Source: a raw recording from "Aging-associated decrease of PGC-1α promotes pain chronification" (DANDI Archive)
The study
The authors ask whether ageing affects how likely pain after an injury is to become chronic in mice, and what part the metabolic regulator PGC-1α plays. In the paper, hindlimb somatosensory cortex neurons were followed by two-photon calcium imaging in awake, resting mice before and after a nerve constriction injury.

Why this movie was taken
It is one raw recording from that work, not chosen for what it shows. Age group, treatment and injury state are not given; no stimulus is recorded. The file says 18-month-old male, hippocampal CA1, GCaMP6s, but its labels are partly placeholders and the paper used GCaMP6f or jRGECO1a in cortex, so age, region and indicator are uncertain. Left: fluorescence, brighter as calcium rises. Right: dF/F against each pixel's 25th percentile in this clip, -9.9% (black) to +145.4% (white), dim pixels damped. The clip covers 0 to 89.34 s in 180 frames, about 0.5 s apart, each averaging 3 raw frames (raw 153-692 of 1803), so brief events are blurred. Displayed pixels are 1.01 µm (native sampling up to 3.04 µm), so each panel is about 390 µm wide. Lightly smoothed; no motion or bleaching correction; view may be rotated or mirrored.

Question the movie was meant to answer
What spontaneous calcium activity, if any, do these neurons show at rest, in which cells and when?

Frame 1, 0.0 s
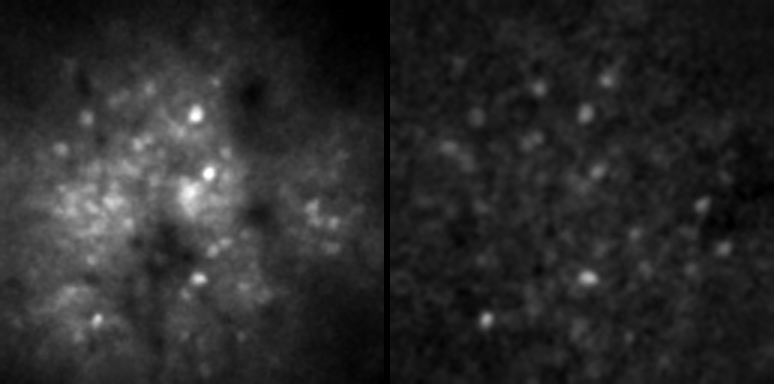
These are neurons carrying a genetically encoded calcium indicator, probably in layered cortex of a resting mouse, although the region, age and exact indicator are uncertain. When such a neuron fires, voltage-gated channels admit calcium, which binds the indicator and brightens it. Pumps and buffers then clear the calcium, and GCaMP6 signals in mouse cortex fall by half in roughly 0.1 to 2 s depending on the variant and how it is expressed (PMC4177405), so each transient is a slow, smoothed report of spiking. Compact spots roughly 10–20 µm across are probably cell bodies, set in a diffuse glow from neuropil and out-of-focus cells. The dark gaps in that glow are probably blood vessels, which lack indicator and absorb light.

With no recorded stimulus, the recording asks which cells become active on their own, and whether they do so singly or together.

At this moment strong somatic activity is sparse. Two cells in the lower half of the field stand well above their own baselines, so they probably fired shortly before or during this frame, while several others are more weakly raised. The two brightest cells in raw fluorescence, in the upper middle, show only modest dF/F, so much of their brightness is baseline, reflecting high expression or resting calcium. The glow between cells is also about 10% above its own baseline across the field, which could be diffuse neuropil activity, but most cell bodies do not stand out from it. One frame cannot tell whether any of this is rising or decaying.

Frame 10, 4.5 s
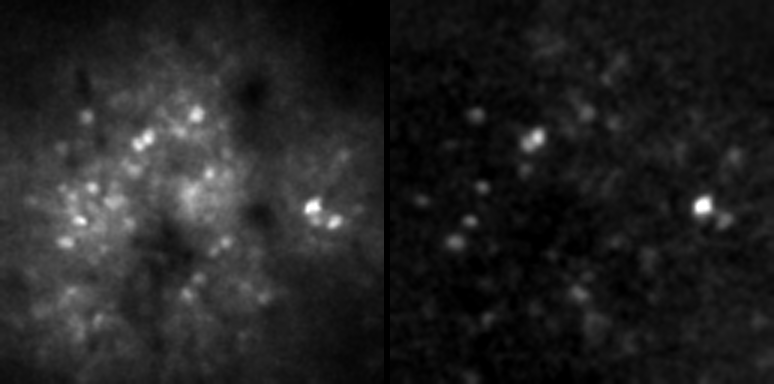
The active set of neurons has turned over. The two lower cells lit at the start fade over about 2 s without re-brightening, which settles the earlier doubt: they had already fired and were clearing calcium. An isolated upper-left cell and the right-hand cell begin to rise at about 1 s. Between 2 and 3 s a larger scattered group switches on, led by two touching cells in the upper left and one in the left-hand cluster, with weaker cells elsewhere. At the same time the neuropil brightens across the whole field, by roughly 10% at 3.0 s, and falls back by 4.5 s. Tissue shift stays under about 1 µm, so sideways motion doesn't explain it. This is partial co-activation of cell bodies on a field-wide neuropil rise, perhaps from shared input, though the 0.5 s sampling cannot order their firing.

The left cell fades by 4.5 s while the pair stays high and two of its neighbours join later. The right-hand cell climbs over several seconds to become the strongest, probably by summing repeated spikes, and its touching lower neighbour appears at 4.5 s. The two initially brightest cells have dimmed, so more of their brightness was transient than I suggested.

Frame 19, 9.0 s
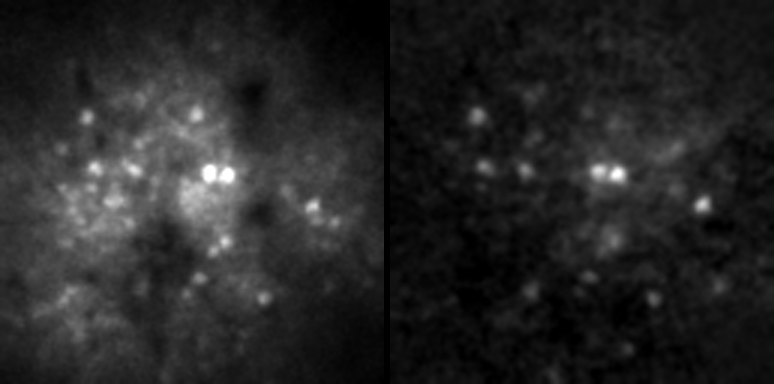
The earlier group of neurons clears its calcium, and by 6.0 s the population reaches a near-quiet point, with only the right-hand cell and traces of the upper-left pair above baseline. Activity then rebuilds cell by cell. A lower-right neuron switches on between 6.0 and 7.0 s and decays by 9.0 s, the usual fast rise and slower clearance. Weaker cells in the lower field follow at 7.5 s, and the isolated upper-left cell, modestly raised earlier, fires again by 8.0 s. The right-hand cell dims, then re-brightens at 7.5–8.0 s, so it probably fired a second bout rather than simply decaying.

Between 8.0 and 9.0 s two adjacent central neurons jump together, the right one having been faintly raised beforehand. Shared input could explain this, though chance coincidence is possible. The neuropil brightens with them, to about 18% above baseline around the centre at 9.0 s while the lower left stays at baseline, and with almost no sideways tissue shift. This looks like a regional neuropil event, with scattered light contributing close to the pair. Most cells remain near baseline, so this is still not a population-wide event.

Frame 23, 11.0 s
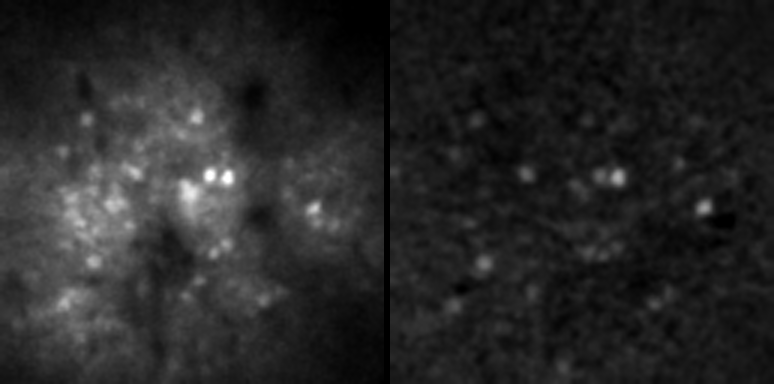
The neurons that fired together are now mostly clearing calcium. Both members of the central pair fall over 2 s, but the right one had peaked at about twice the left's dF/F and stays clearly higher, so the two probably had different spike loads. Their joint onset therefore doesn't mean identical activity. The isolated upper-left cell and its left-cluster neighbour fade too, and the strong diffuse rise around the pair is much weaker by 9.5 s.

Activity continues in single cells. The neuron left of the pair, weakly raised before, jumps at 10.0 s and mostly drops back by 10.5 s, probably a brief burst. A lower-left neuron lights at 11.0 s as the others decline, so firing passes between cells rather than spreading as a wave.

The tissue steps sideways by about 2 µm at 10.0 s and stays there to 11.0 s, leaving dark edges beside the right-hand cell. That cell's drop and partial recovery, and the new bright wedge below the pair, could therefore reflect a changed focal plane rather than spiking.

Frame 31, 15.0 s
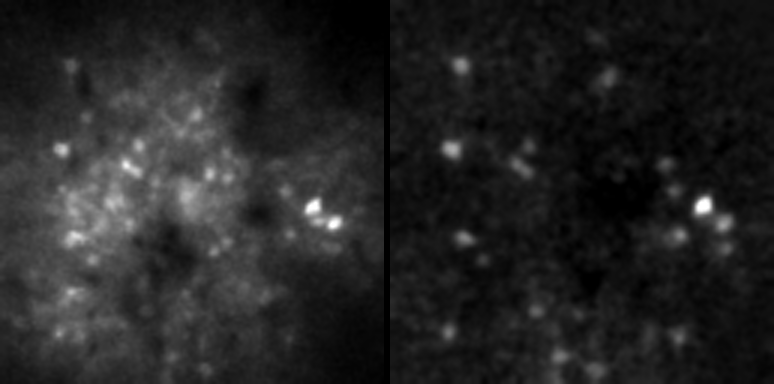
The right-hand neuron enters a strong, sustained bout, and cells close to it become active in turn. Its calcium climbs from 11.0 s to a plateau from about 12.5 s and stays near it through 15.0 s, so repeated spiking probably keeps pace with clearance. This makes a focal shift alone an unlikely explanation for its brightening.

The neuropil brightens across the whole field at 12.5–13.0 s, by roughly 10–15%, as the right-hand bout builds and several cells switch on, and is back near baseline within about 1 s. That timing suggests a brief, shared synaptic drive, though the movie doesn't report synapses.

The touching lower neighbour of the right-hand cell lights at 13.0 s, dims and recovers by 15.0 s, another nearby cell peaks at 13.5 s, and two below are raised by 14.5 s. These differing time courses argue against mere scattered light from the bright cell. Shared local input is possible, but so is chance.

Elsewhere firing stays scattered. The lower-left neuron peaks around 11.5–12.5 s and decays over about 2–3 s, as does a cell beside the upper vessel after its peak near 13 s. The central pair finally nears baseline, and two upper-left cells jump at 15.0 s, when the centre dips slightly below its baseline.

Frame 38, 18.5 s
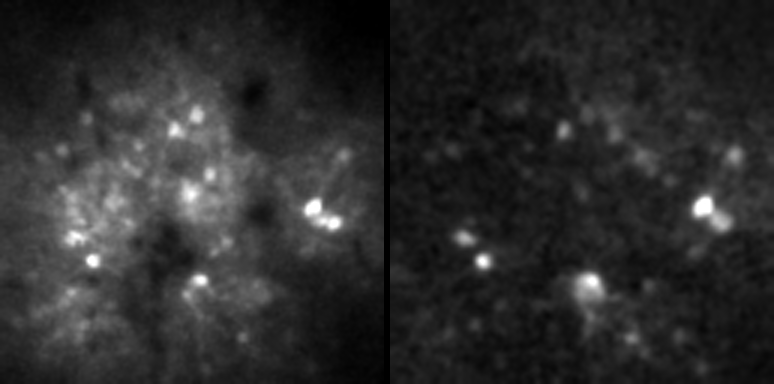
Firing passes to a new set of neurons while the right-hand cell keeps its calcium high throughout, so it has probably been spiking repeatedly since about 12 s. The two upper-left cells that were high at 15.0 s fade without a second bout, mostly by 17.0 s. Between 16.0 and 17.0 s about ten scattered cells brighten, in the upper middle, lower right and right-hand group, which is a partial co-activation although most are weak. The strongest is an upper-middle neuron that peaks near 17.5 s and is decaying by 18.5 s. A lower-central neuron appears at 17.5 s and builds through 18.5 s, a slower climb that suggests a burst. Its signal extends into a halo and thin downward strand, probably dendrites admitting calcium as spikes travel back into them, though neuropil or another cell may contribute. A lower-left neuron joins at 18.0 s, its second bout after the one near 12 s, and its neighbour brightens at 18.5 s.

The lower neighbour of the right-hand cell strengthens at 17.0 s and merges with it in the image. By 18.5 s the neuropil is brightening again, most on the right side and in the centre, without a matching tissue shift. Most cell bodies stay quiet.

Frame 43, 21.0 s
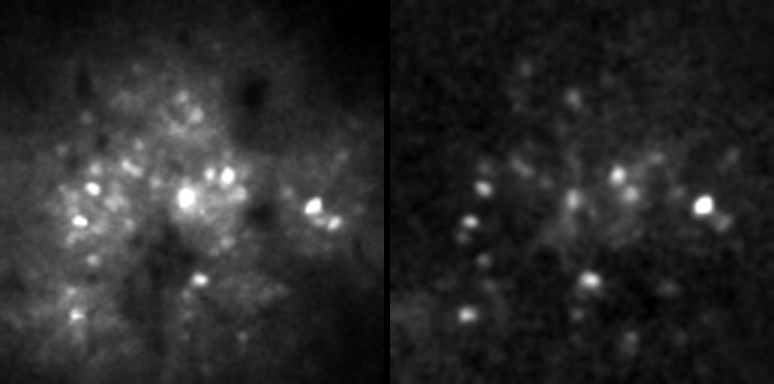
A near-simultaneous recruitment of scattered neurons interrupts the cell-by-cell firing. Between 20.0 and 21.0 s, two left-cluster cells, a lower-left cell and a central neuron brighten together, with a diffuse rise around the centre. As at 2–3 s, this is partial co-activation, perhaps from shared input, and tissue shift is too small to explain the separate compact bodies.

Beforehand, activity is staggered. At 19.0 s the neuropil brightens across the field, by about 10% or more in most regions, as a small lower-right neuron jumps and both members of the central pair rise, the two that fired together at 9 s. By 19.5 s only the right member climbs on, and it stays raised as its neighbour below builds, while the left member decays. The pair can therefore start together and then part. The earlier lower-left pair clears over about 2 s, and the right-hand cell remains high, consistent with continued spiking.

The lower-central neuron decays until 20.0 s, then fires again at 20.5 s. Its body re-brightens while the arch-shaped halo and strand fade, which weakens my reading of them as its own dendrites; another cell or neuropil is now at least as likely.

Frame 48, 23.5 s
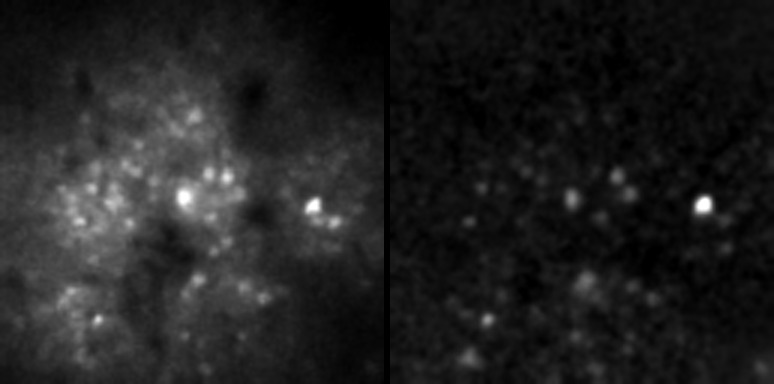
The neurons recruited together at 20–21 s are now clearing calcium, so that co-activation was a single brief episode. The left-cluster cells and the lower-left cell fade over about 2 s. The central neuron and the right member of the central pair rise until about 21.5 s before declining slowly, so they probably fired slightly longer. The left member of the pair is back near its baseline by 22.5–23.5 s, so its partner is active alone. The diffuse glow and faint strands around the central neuron fade by 22.0 s while its body stays bright, which fits a short neuropil input better than lasting cell-body scatter.

Firing then moves to the lower field. At 22.0 s several lower-left cells and a hazy patch beside them brighten together, perhaps through shared local input. One small cell peaks at 22.5 s and decays; the patch is weaker by 23.0 s. Two cells right of the lower-central neuron rise at 22.5 s, then fade. The lower-central body dims into a broader haze by 23.5 s, suggesting another source or a focal shift.

The right-hand cell stays high, consistent with continued spiking.

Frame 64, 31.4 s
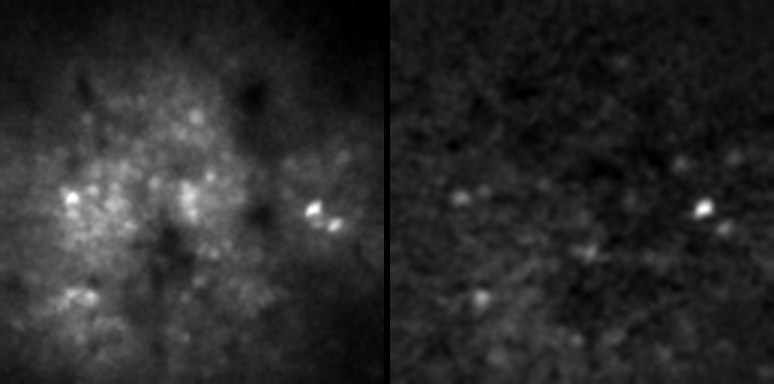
The network passes through a quieter spell, then several neurons become active again. The lower-field cells clear most of their calcium by 25.0 s, so their co-activation was brief. The central group fades more slowly, to near baseline by about 28 s, although the left member of the central pair re-joins its partner at 24.0 s. The right-hand cell steps down to its lowest level since about 12 s by 29.9 s, which suggests that its spiking slowed and clearance caught up.

Firing in the lull is isolated but not absent. A left-cluster neuron jumps at 26.5 s with a weaker upper-left cell. A neuron above the upper vessel switches on at 27.9 s, peaks at 28.4 s as the strongest in the field, and has fallen to about a quarter of that by 29.9 s, consistent with a short burst. A weaker cell between the centre and the right-hand group fires with it, on a small field-wide neuropil rise.

From 30.9 s the right-hand cell climbs again, probably in a new bout, and its lower neighbour rises with it. A left-cluster cell and a lower-left cell are also raised by 31.4 s, so shared input is possible. A streaky diffuse rise builds at lower left; it may be neuropil activity, but the tissue is now shifting by 1–2 µm and blurring, so motion contributes.

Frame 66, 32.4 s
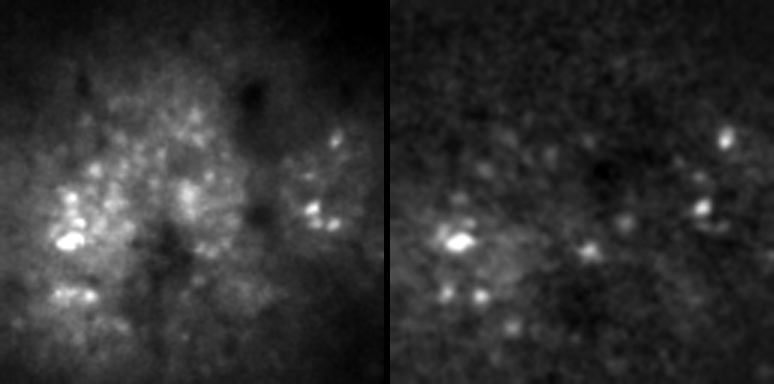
The activity that began at 31.4 s grows into a recruitment of the left side, so it was the start of another partial co-activation. The left-cluster neuron that fired near 3 s jumps within one sample at 31.9 s and by 32.4 s is the strongest in the field, consistent with a burst of spikes. Two bodies touching it join at 32.4 s, though its scattered light may contribute. The lower-left cell reaches a plateau at 31.9–32.4 s, and a neighbour and another cell below it follow, while the earlier left-cluster cell fades.

The haze beside these cells doubles at 31.9 s, in the same sample as the strongest cell's onset, and is only slightly weaker at 32.4 s. Neuropil input and spiking therefore coincide at this sampling, and neither can be shown to lead. The tissue is displaced by about 1 µm, so motion may add to the haze.

Far away, a neuron above the right-hand cell also jumps at 32.4 s, and a cell just above the lower-central neuron builds while that neuron stays at baseline, so recruitment isn't purely local. The right-hand cell and its lower neighbour decline, so the event doesn't include everyone.

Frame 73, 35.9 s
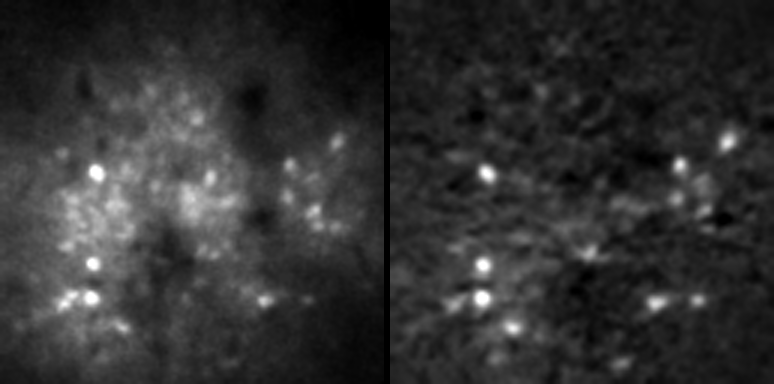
The left-sided episode clears, then a wider scattered set of neurons is recruited. The strongest left-cluster cell holds its calcium until about 33.4 s and has lost only about half by 34.9 s, so it probably fired for a second or more. Activity rebuilds in steps. The neuron between that cluster and the lower-left cells, which also fired near 12 and 18 s, is near baseline at 33.9 s but at its maximum at 34.9 s, as a cell below also re-brightens, and a neuron at the edge of the right-hand group peaks at 35.4 s. At 35.9 s a cell at the upper edge of the left cluster, the lower-left cell, the neuron above the right-hand cell and two lower-right cells rise together. The second and third of these had dimmed first, so they probably fired new bouts. The isolated upper-left cell stays below its own baseline, so it isn't part of this group.

Such distant cells could share input. The tissue is displaced by about 3–4 µm from 33.4 to 35.9 s. That explains the dark edges and probably much of the diffuse rise, and it exaggerates the right-hand cell's drop, since that cell remains well above baseline when followed with the tissue. Motion doesn't explain the later, staggered onsets of compact bodies.

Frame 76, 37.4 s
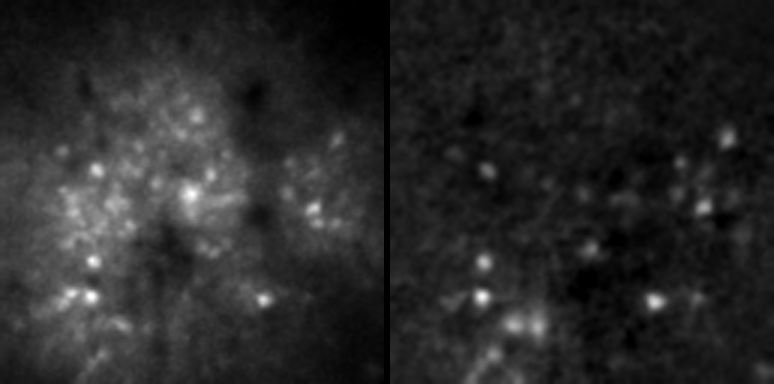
The scattered recruitment at 35.9 s is a brief episode that the cells leave at different rates. The cell at the left cluster's upper edge, the neuron between the left cluster and the lower-left cells, and the edge cell of the right-hand group mostly decline as calcium clears. The brightest lower-left cell stays high until about 36.9 s, and the stronger lower-right neuron climbs to a peak then, so both probably kept spiking after the others stopped.

Activity then shifts to the lower left. A neuron beside an already active, slowly fading cell appears at 36.9 s and matches it by 37.4 s, while a curved strand and small bodies below brighten. The strand could be an active process or several blurred cells. A faint haze nearby at 36.4 s may be neuropil input, but motion is also possible.

The right-hand cell re-brightens at 36.9 s, perhaps from a new bout. The displaced tissue returns to within about 1 µm of its place by 37.4 s, so the streaky background clears and restored focus may contribute.

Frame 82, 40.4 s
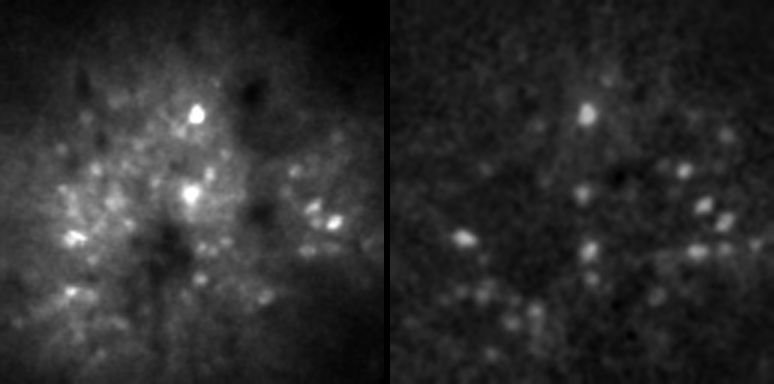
The last episode drains away, and a new scattered set of neurons is recruited. The lower-left and lower-right cells lose most of their calcium between 37.4 and 39.4 s with no clear second bout. Meanwhile the cell just above the lower-central neuron climbs slowly to about 39.4 s, probably summing repeated spikes, and the lower-central neuron itself fires again at 39.4 s, its first bout since the one that ended near 24 s, and is fading by 40.4 s.

Recruitment then speeds up, on a field-wide neuropil rise of roughly 10% that peaks near 39.9 s with the tissue steady. At 39.9 s a neuron at the near edge of the right-hand group switches on as the central neuron rises and a left-cluster cell begins to brighten. At 40.4 s one of the two upper-middle cells that were brightest at the start jumps from near baseline to among the strongest in the field, a burst onset within one sample, as several right-hand cells appear. Shared input could link such distant cells.

One of them is the right-hand cell's touching lower neighbour, which lights exactly where a dark patch had been. That patch was therefore this neuron below its own baseline, not simply a motion edge.

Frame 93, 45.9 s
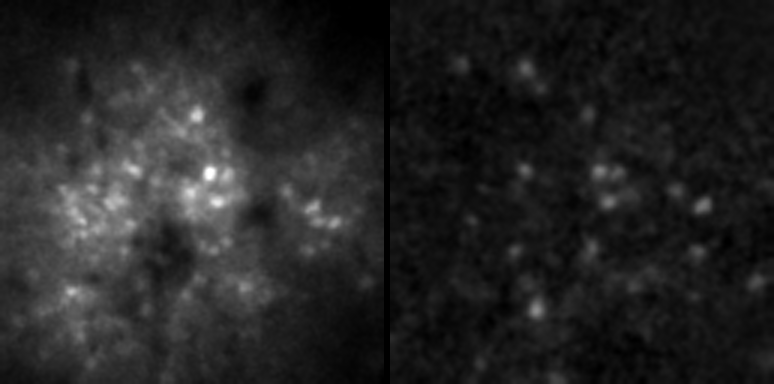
The scattered recruitment clears unevenly, and activity then concentrates in the central group. The upper-middle neuron stays high at 41.4 s, then decays over about 3 s with no clear second bout, consistent with one strong burst. The left-cluster cell fades sooner. In the right-hand group, the near-edge cell has faded by 41.4 s as a lower cell becomes the strongest. It holds until about 43.4 s, so it probably fired longer. The right-hand cell rises once more near 43 s and then drifts down.

A central neuron just below the central pair switches on by 42.4 s, dims by 43.9 s, then re-brightens by 44.9 s alongside the right member of the pair, probably a second bout. That member's place was distinctly dark at 41.4 s, so it had been a quiet cell below its own baseline. Its left partner strengthens by 45.4 s. The first rise comes with a field-wide neuropil brightening of about 10–15% at 42.4–42.9 s, and a weaker haze returns at 44.9 s, both with the tissue steady. The glow fades faster than the bodies, suggesting brief shared input.

Elsewhere, a lower-left neuron fires at 44.4–44.9 s. In the upper field, one neuron fires by 42.9 s and fades as its neighbour lights at 45.4 s: activity still passes between cells.

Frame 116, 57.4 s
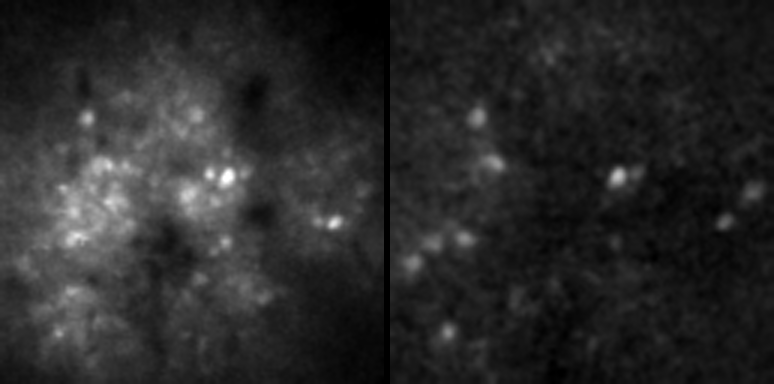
The network alternates between a few persistently active neurons and a new left-sided recruitment, while the right-hand cell falls silent. That cell, active since the start, declines from 47.9 s to its baseline by about 51 s and stays there. Its touching lower neighbour fires instead, briefly near 53 s and strongly from 55.4 s, so the loss isn't a general fading of this region.

The isolated upper-left cell rises by 47.4 s, is strong at 49.9 s, nears baseline at 53.4 s and is high again at 55.4 s, so it fired two separate bouts with clearance between.

Activity also changes hands within the central row. The right-most cell is briefly strong at 49.9 s, the left member of the central pair fires alone at 50.4–50.9 s, then the right member jumps at 52.4 s and stays raised through 57.4 s as the left wanes, probably with repeated spiking. The neuropil right of the centre brightens at 52.4–52.9 s and leaves a thin streak at 53.4 s with the tissue still, so an active process is likelier than motion.

By 56.9 s several left-cluster cells, quiet at 55.9 s, are raised together amid a diffuse glow, and one lower-left cell follows by 57.4 s. Shared input with neuropil activity is plausible, and tissue shift is negligible.

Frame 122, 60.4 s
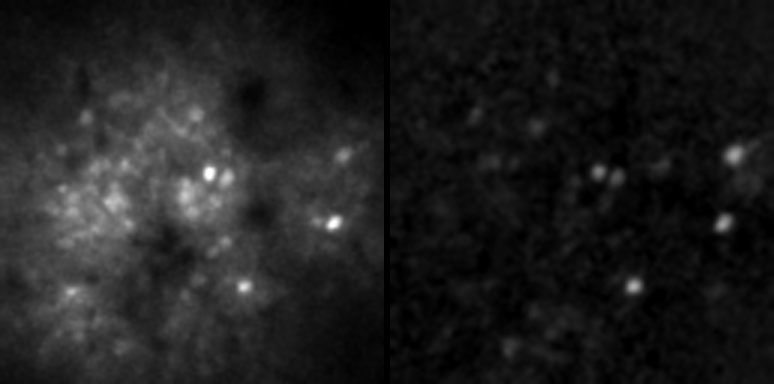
The left-sided recruitment proves brief, and firing moves through the central row and then to the right side. Left-cluster and lower-left cells lose most of their calcium by 58.9 s without a second bout, and the isolated upper-left cell clears more slowly. The diffuse glow is largely gone by 57.9 s, before the bodies, so it was probably short neuropil input rather than lasting cell-body scatter.

In the central pair, the left member switches on within one sample at 58.4 s while the right is already raised; their left neighbour joins at 58.9 s but fades within about 1 s. This stepwise order could reflect local coupling, but three cells are too few to call it a wave.

A lower-field neuron, faintly raised at 58.9 s, jumps at 59.4 s together with the right-hand cell's lower neighbour, which was still clearing its earlier bout, and both stay high, consistent with continued spiking. The right-hand cell itself stays at baseline. A neuron above it, slightly beyond the one that fired at 32 and 36 s, follows at 59.9 s and is still high at 60.4 s, with a thin strand beside it, perhaps a dendrite. Shared input or chance could explain this staggered group, since there is little accompanying neuropil rise.

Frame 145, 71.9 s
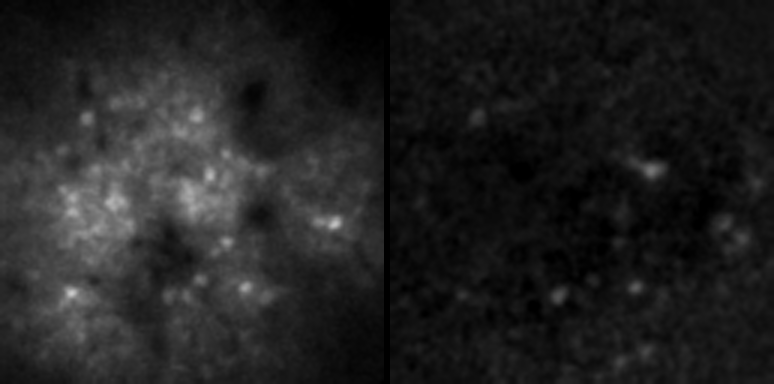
The firing neurons turn over almost completely, in a succession of small, scattered groups. The right-hand cell's lower neighbour, the neuron above it and the central pair clear by about 64 s, and the right-hand cell stays silent. As the lower-field neuron dims, its right neighbour switches on at 61.9 s and largely clears by 64.4 s, consistent with a short burst.

At 63.4–64.4 s the isolated upper-left cell, already faintly raised, climbs to its strongest level so far as a neuron below the central group and one right of the central row switch on, with little rise in the wider neuropil. By 65.9 s those are declining while several small cells between the centre and the lower field are raised, so the active set shifts again. Most signals are weak at 67.9 s.

Between 68.9 and 69.9 s another group lights within about 1 s: a cell to the left of the lower-central neuron, the right-hand cell's lower neighbour and a neuron beyond it. The lower-field neuron, which had fired again at 66.9 s, re-brightens with them. Shared input is possible, but four cells could also coincide by chance.

By 71.9 s these cells are clearing. An elongated signal right of the central row lies slightly beside the earlier body, so it could be a neighbouring cell or process, or a focal shift.

